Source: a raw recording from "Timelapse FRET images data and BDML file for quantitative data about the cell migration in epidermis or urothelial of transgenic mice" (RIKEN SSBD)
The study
The authors use intravital two-photon imaging to compare cell movement in ear epidermis and bladder urothelium of anaesthetised adult mice expressing the ERK FRET sensor EKAREV. Across the collection, tissue is unwounded, needle-wounded (skin) or laser-ablated (bladder), and some wounded mice received the MEK inhibitor PD0325901.

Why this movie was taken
It is one of several recordings of unwounded bladder urothelium; the file name indicates use for tracking nuclear displacement. No wound or drug is recorded. The sensor is the nuclear form, EKAREV-NLS. Grey is the CFP channel alone, not a ratio, so brightness does not report ERK activity. Single panel, 512 x 512 pixels, 0.764 µm/pixel (about 391 µm across), excitation 840 nm. 99 frames, 6 min apart, 0 to 588 min (9.8 h); three opening frames and the last are omitted. Each frame is one optical plane, apparently chosen from a z-stack; focus varies, so the layer in view and brightness can change for optical reasons. Frames are not aligned: whole-field jumps can be animal or stage motion. Light smoothing, fixed contrast, gamma 0.6.

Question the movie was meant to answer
Do nuclei in unwounded urothelium change position relative to their neighbours over hours, and if so, how far and in what directions?

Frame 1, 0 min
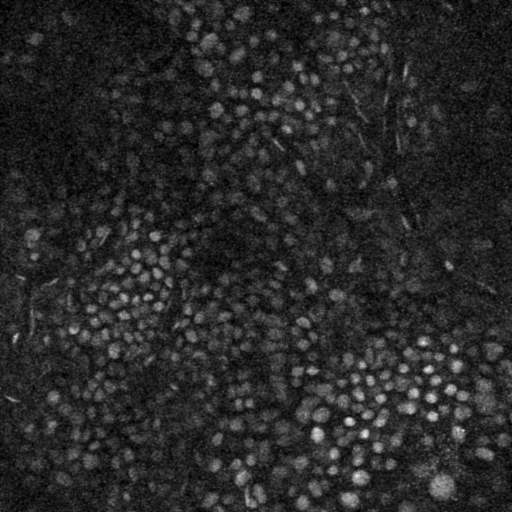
The bladder urothelium is a thin, layered barrier between urine and the wall: small basal cells rest on the basement membrane, intermediate cells lie above them, and large, often polyploid umbrella cells seal the lumen. It must stretch and fold as the bladder fills. In adult mice it is known to renew very slowly, over months, yet regenerates fast after injury. Each visible nucleus carries EKAREV-NLS, used here only as a position marker, since CFP alone does not report ERK activity. The experiment asks whether cells in uninjured epithelium hold their places or slide past neighbours over hours, a baseline for comparison with wounded tissue.

At the start, the wall is undulating, so one optical plane cuts several layers. Crowded, rounded nuclei about 8–9 µm across form separate patches, probably basal and intermediate cells. Larger nuclei lie among and beside them, including one near 20 µm across below the patch in the close-up, probably an umbrella cell. Thin, elongated nuclei, some lined up along dark tracks, are probably endothelial or other stromal cells of the lamina propria. The epithelium looks intact, with no gap or obvious mitotic figure. One frame cannot show movement; that requires following nuclei against their neighbours.

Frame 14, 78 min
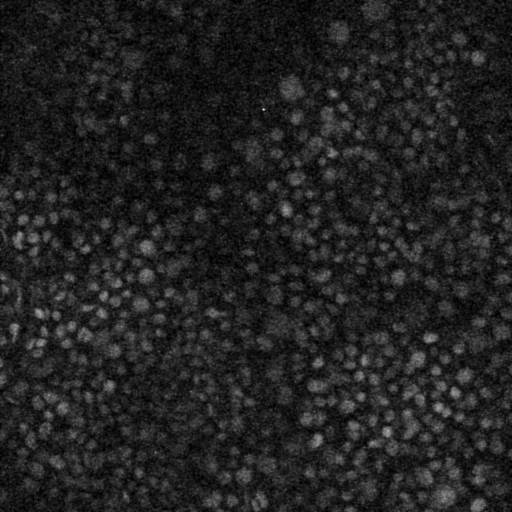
The urothelium mostly holds its arrangement; what changes is which layer the plane cuts. By 6 min the nuclei of the lower-right patch and much of the upper edge have been replaced, including the large nucleus below that patch, far too abruptly for crawling. The left-central patch and several thin stromal nuclei keep their places, so the wall or focal plane shifted unevenly across the field.

From 12 min, cells can be followed. Two large, probably umbrella-cell nuclei at the edge of the upper patch stay about 55–58 µm apart, and a bright nucleus at the rim of the lower-right patch drifts only about 5 µm. Upper nuclei move about 5–7 µm in one direction and lower-left ones about 1 µm, yet most stay within 2–3 µm of their place among immediate neighbours, as expected where junctions and basement-membrane adhesion hold them.

Meanwhile the thin stromal nuclei fade and epithelial nuclei fill the gaps between patches. From about 66 min a large nucleus is again visible where the first one was lost. Both fit a plane moving lumenward, perhaps because the bladder is filling or relaxing. The extra nuclei need not mean proliferation, and I see no clear division.

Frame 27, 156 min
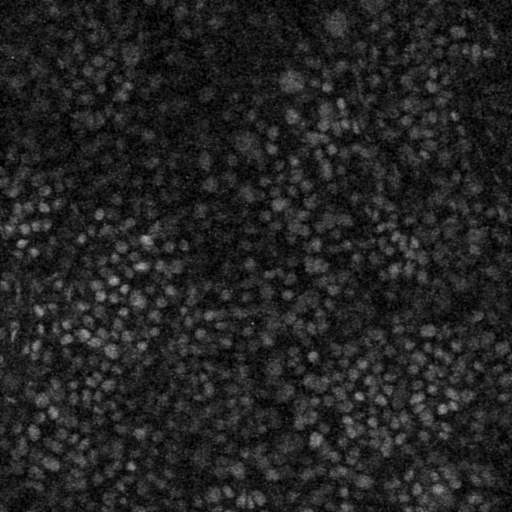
The urothelial cells keep their neighbours while the section slides through them again. The two large, probably umbrella-cell nuclei stay about 55–56 µm apart, and both, like the nucleus at the rim of the lower-right patch, shift about 5–7 µm in nearly the same direction. Most of the common shift across the field comes in abrupt steps at 84 and 138 min, so the cells are carried together, partly by animal or stage motion, and do not crawl independently.

The large changes are in depth. By 90 min the large nucleus below the lower-right patch has given way to a cluster of small ones, and a small-celled cluster emerges above that patch as the gap between them empties. The plane has therefore probably moved back toward basal cells and stroma there, so the earlier lumenward drift did not continue.

Inside the lower-right patch, a close bright pair stands near the same place at 78 and again at 144–156 min. Its spacing grows from about 7 to 9 µm and its orientation differs, so these need not be the same two cells. Such partial recovery fits a wall moving in and out of focus, perhaps by slow filling or muscle tone, better than neighbour exchange. I see no clear division.

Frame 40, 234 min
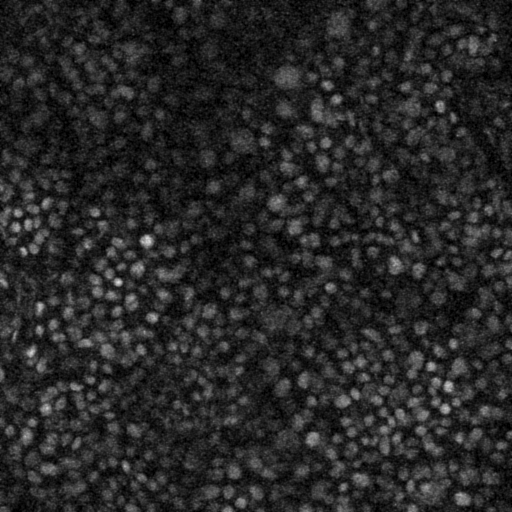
The urothelium still holds together as a sheet, though it deforms slightly. The two large, probably umbrella-cell nuclei remain about 55–56 µm apart, but the line joining them turns by roughly 7°, a relative shift of about 7 µm. A third large nucleus keeps nearly the same spacing from its neighbour, while the rim nucleus of the lower-right patch moves about 5–6 µm. Gentle shear or tilting of the wall explains this more simply than cells crawling past one another, although the blurred nuclear centres add a few micrometres of uncertainty.

The clearest change is above the lower-right patch. Its small-celled cluster persists to 192 min, then by 210 min gives way to fewer, larger nuclei, probably intermediate cells, and a large nucleus re-emerges below the patch. The plane has probably moved lumenward there, reversing the earlier basal drift. Because landmarks elsewhere remain, local folding is likely.

Inside the patch, the close bright pair becomes unequal as one nucleus outshines the other, but the two stay about 8–10 µm apart throughout. The change is therefore one of depth, not separation. I see no clear division.

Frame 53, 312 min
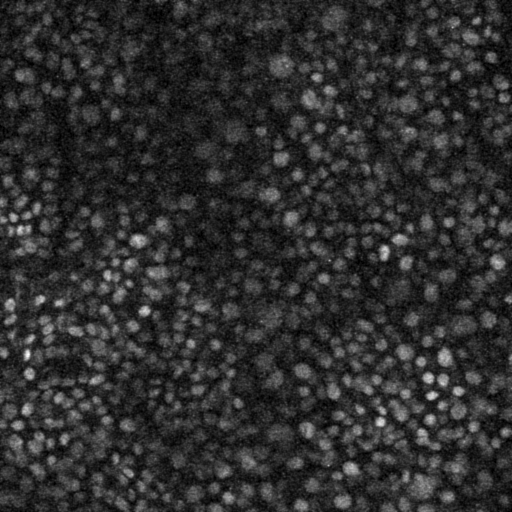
The urothelium is carried along as a slowly deforming sheet, and neighbours largely stay together. Most nuclei I can follow are displaced in roughly one direction, by about 5–12 µm over 78 min. The displacement is uneven in time: much of it comes in whole-field steps at 246–252 and 294–300 min, with little movement between. Such jumps suggest stage, focus or animal motion more than steady crawling. The two large, probably umbrella-cell nuclei remain about 53–55 µm apart.

Inside the lower-right patch, a close bright pair of small nuclei stays recognisable throughout, about 10–12 µm apart. A larger nucleus beside it moves about 12 µm while the pair moves about 5–7 µm. If that nucleus lies in a more superficial layer, the layers may be shearing slightly, though tilt of the wall would look similar.

Above that patch, a second bright nucleus stands out beside an existing one. It was already there, faintly, by 246 min, about 15–16 µm away, so it came into focus rather than arising by division.

Toward the lateral edges, rounded nuclei replace some of the thin stromal profiles, so the plane has probably shifted lumenward there.

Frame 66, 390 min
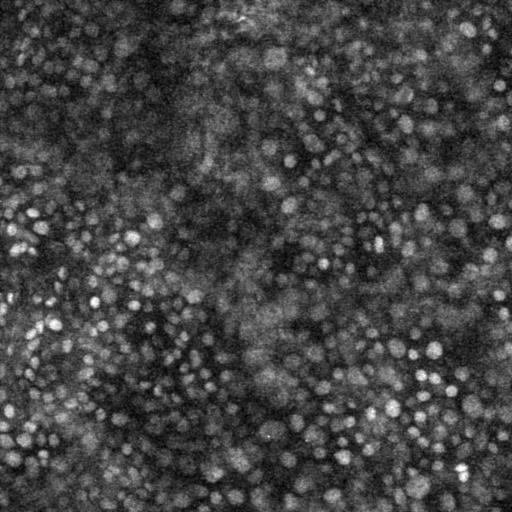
The urothelium still moves mainly as a deforming sheet. Most cells I can follow are displaced by about 5–11 µm in broadly the same direction as before, with the largest jump at 348 min. In the lower-right patch, the close nuclear pair stays about 11 µm apart and its small neighbours keep their arrangement. Cells nearer the field centre move about 10 µm while that pair moves about 6 µm, so the tissue is probably stretching or shearing slightly. The larger nucleus beside the pair ends about 4 µm farther away, weak support for sliding between layers.

The whole field brightens, continuing a slow rise from about 130 min: nuclei by roughly half, the diffuse signal between them about twofold. Because all regions rise together and smoothly, local depth change alone is unlikely; clearer optics through the wall, more excitation, autofluorescence or more sensor remain open. A textured streak seen from about 336 min in the upper tissue is local, probably umbrella-cell surface or cytoplasm entering the plane.

Two compact, bright nuclei about 7–8 µm apart stand out below the lower-right patch by 366 min. They were already an unequal close pair at 342 min and brightened in place with no mitotic figure, so they probably came into focus.

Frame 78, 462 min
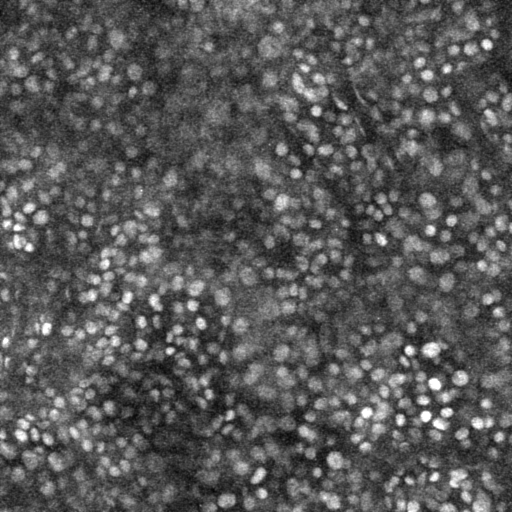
The urothelium is cut at a different depth in places partway through this interval, while its cells show no clear neighbour exchange. A whole-field step at 414–420 min carries the nuclei about 2–3 µm. Across most of the tissue the same nuclei persist through it; in the lower-right patch and below it, several fade while others brighten, which fits a local change of depth. Thin, elongated profiles appear along a dark track in the upper-right tissue and later near the left margin, where epithelial nuclei thin out. These are probably suburothelial capillary or fibroblast nuclei, so the plane has likely moved basally in those areas.

In the lower-right patch, a large nucleus and its small neighbour stay about 16–17 µm apart between 390 and 462 min. Narrow nuclei crowd beside the large one at 438–450 min before its rounded profile is clear again, which fits the wall moving through focus. Of the long-followed close pair, one nucleus fades at 420–426 min while the other brightens sharply in place and stays traceable. The two compact nuclei below the patch merge into a cluster of small ones by about 432 min, so recent division cannot be tested. The upper streak disappears, a depth effect, although nuclei and background elsewhere keep brightening.

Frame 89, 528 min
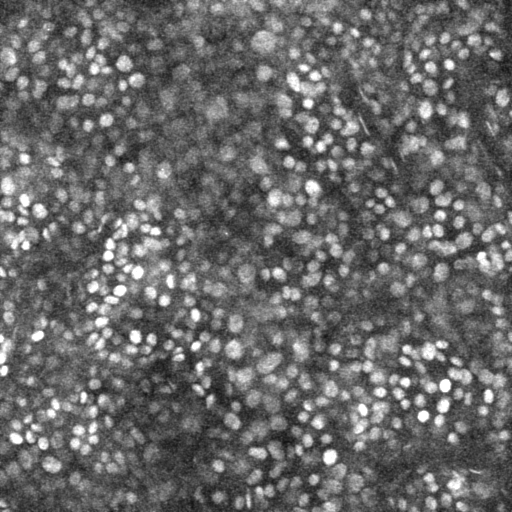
Most urothelial cells still hold their places, but one cell in the lower-right patch shows a clear individual displacement. Its compact, very bright nucleus, the surviving member of the earlier close pair, shifts about 8 µm, roughly one nuclear diameter, toward a large rounded neighbour. The shift builds steadily, mostly after 486 min, while the large nucleus above it and the bright one below move only about 2 µm. Whole-field motion cannot explain that difference. The cell may be squeezing between neighbours, or its nucleus may be sliding within the cell; if it lies at another depth, local shear would look similar. It is not unique: about 3–4% of trackable nuclei shift 8 µm or more relative to their neighbours here, although some of these may be tracking errors and most nuclei shift only about 3 µm.

Elsewhere the sheet moves together: two large nuclei beside the upper patch travel about 6–8 µm while staying about 23–25 µm apart, and a rosette of small, probably basal cells nearby keeps its arrangement. Thin, probably stromal profiles persist or sharpen along the dark tracks, and small nuclei fade below the left-central patch, so the plane probably cuts slightly more basally there. I see no clear division.

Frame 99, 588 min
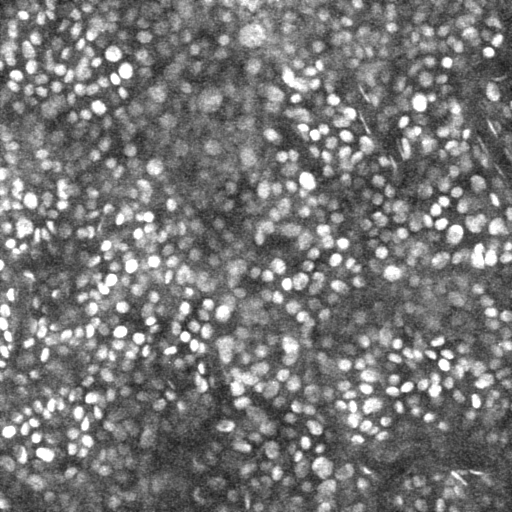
The urothelium ends the recording as a coherent but deforming sheet. Two large nuclei at the edge of the upper-left patch move about 10 µm yet stay about 15–16 µm apart; elsewhere most nuclei move about 7–9 µm, partly in whole-field steps at 534 and 576 min. Two thin profiles along the upper-right dark track end within about 2 µm of where they were. If these are stromal nuclei or fibres, the epithelium may be shearing over its lamina propria as the wall folds or stretches, though a tilting plane could contribute.

In the lower-right patch, the nucleus described as moving individually dims at 534–546 min while a neighbour about 11 µm away brightens, but it never disappears. It can be followed from frame to frame until about 570 min, then fades beside the bright nucleus below it. Its displacement therefore remains the best candidate for movement of a single cell, although its changing size and brightness show that it also moved through the plane.

More small nuclei and thin profiles sharpen late, so the plane probably lies more basally in places. The continuing field-wide brightening cannot be read as more sensor expression. Over 9.8 h, I find no convincing neighbour exchange or division, but depth changes prevent ruling out rare events.

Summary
The bladder urothelium is a layered barrier. Basal cells anchor it to the basement membrane, intermediate cells lie above, and large umbrella cells seal the lumen, while adhesion lets the sheet stretch and fold without breaking. Here, the unwounded tissue behaves as a coherent but deforming sheet. Between 0 and 6 min nuclei in the lower-right patch and upper edge are replaced too abruptly for crawling, while the left-central patch persists, so the plane or wall shifted unevenly. From 12 to about 312 min, two large, probably umbrella-cell nuclei stay about 53–58 µm apart, although the line joining them turns slightly by 234 min. From 234 min to the end most trackable cells are displaced in broadly one direction, by about 4–12 µm per hour or so, largely in whole-field steps about an hour apart (for example 246–252, 294–300, 348, 414–420, 474, 534 and 576 min). At 414–432 min the layer in view changes again, mainly around the lower-right patch. By 588 min the movement is uneven: most nuclei travel 7–10 µm in the last hour, thin profiles in the upper-right tissue less than 2 µm. From about 130 min the whole field brightens steadily. I saw no gap or clear division.

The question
The movie answers partly. Nuclei mostly keep their neighbours: over each 60–78 min, most shift only about 2–3 µm relative to the nuclei around them. The large pair (12–312 min) and the close small pair (246–414 min) hold their spacing within a few micrometres while being carried along. Regional differences of several micrometres per hour fit stretch, shear or tilt. The shared displacement is roughly one-directional, but its stepwise timing points partly to stage, focus or animal motion, and it is not migration past neighbours. The best candidate for individual movement, about 8 µm between 462 and 528 min, stays traceable to about 570 min; only a few per cent of nuclei move that far relative to their neighbours, and some of those may be errors. Because single planes change depth, especially at 0–6, 84–90 and 414–432 min, rare exchanges cannot be excluded, nor true 3D distances measured.

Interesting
1. The epithelium may slide over its lamina propria. One large upper nucleus, followed without a break, travels about 45 µm between 156 and 588 min. Thin, probably stromal profiles reappear within about 10 µm of their 0 min positions, and between 432 and 588 min two of them drift about 6 µm in a different direction while nearby nuclei move about 16 µm. Confidence is moderate, since their identity and tilt are uncertain. Registering full z-stacks to collagen second harmonic and labelled vessels would test it.

2. The two large nuclei about 16 µm apart that move together at the end could share one cell. Mouse umbrella cells are polyploid and often binucleate (PMC11822673), but these nuclei are only about 12 µm across and could belong to two adjoining intermediate cells. Confidence is low. A membrane label with uroplakin and DNA-content staining would decide.

3. Nuclei and the diffuse signal between them brighten smoothly from about 130 min, roughly sevenfold or more by the end, in every part of the field and straight through the steps. Another unwounded bladder recording instead dims, so this is not a general property of the tissue. A clearer light path is possible, because in a published protocol of this kind the urothelium is viewed through the bladder wall (PMC5112504); changed excitation, sensor level, autofluorescence or stress from long imaging are others. Confidence in a biological cause is low. Recorded laser power, depth-matched intensities and sensor-negative mice would separate these.

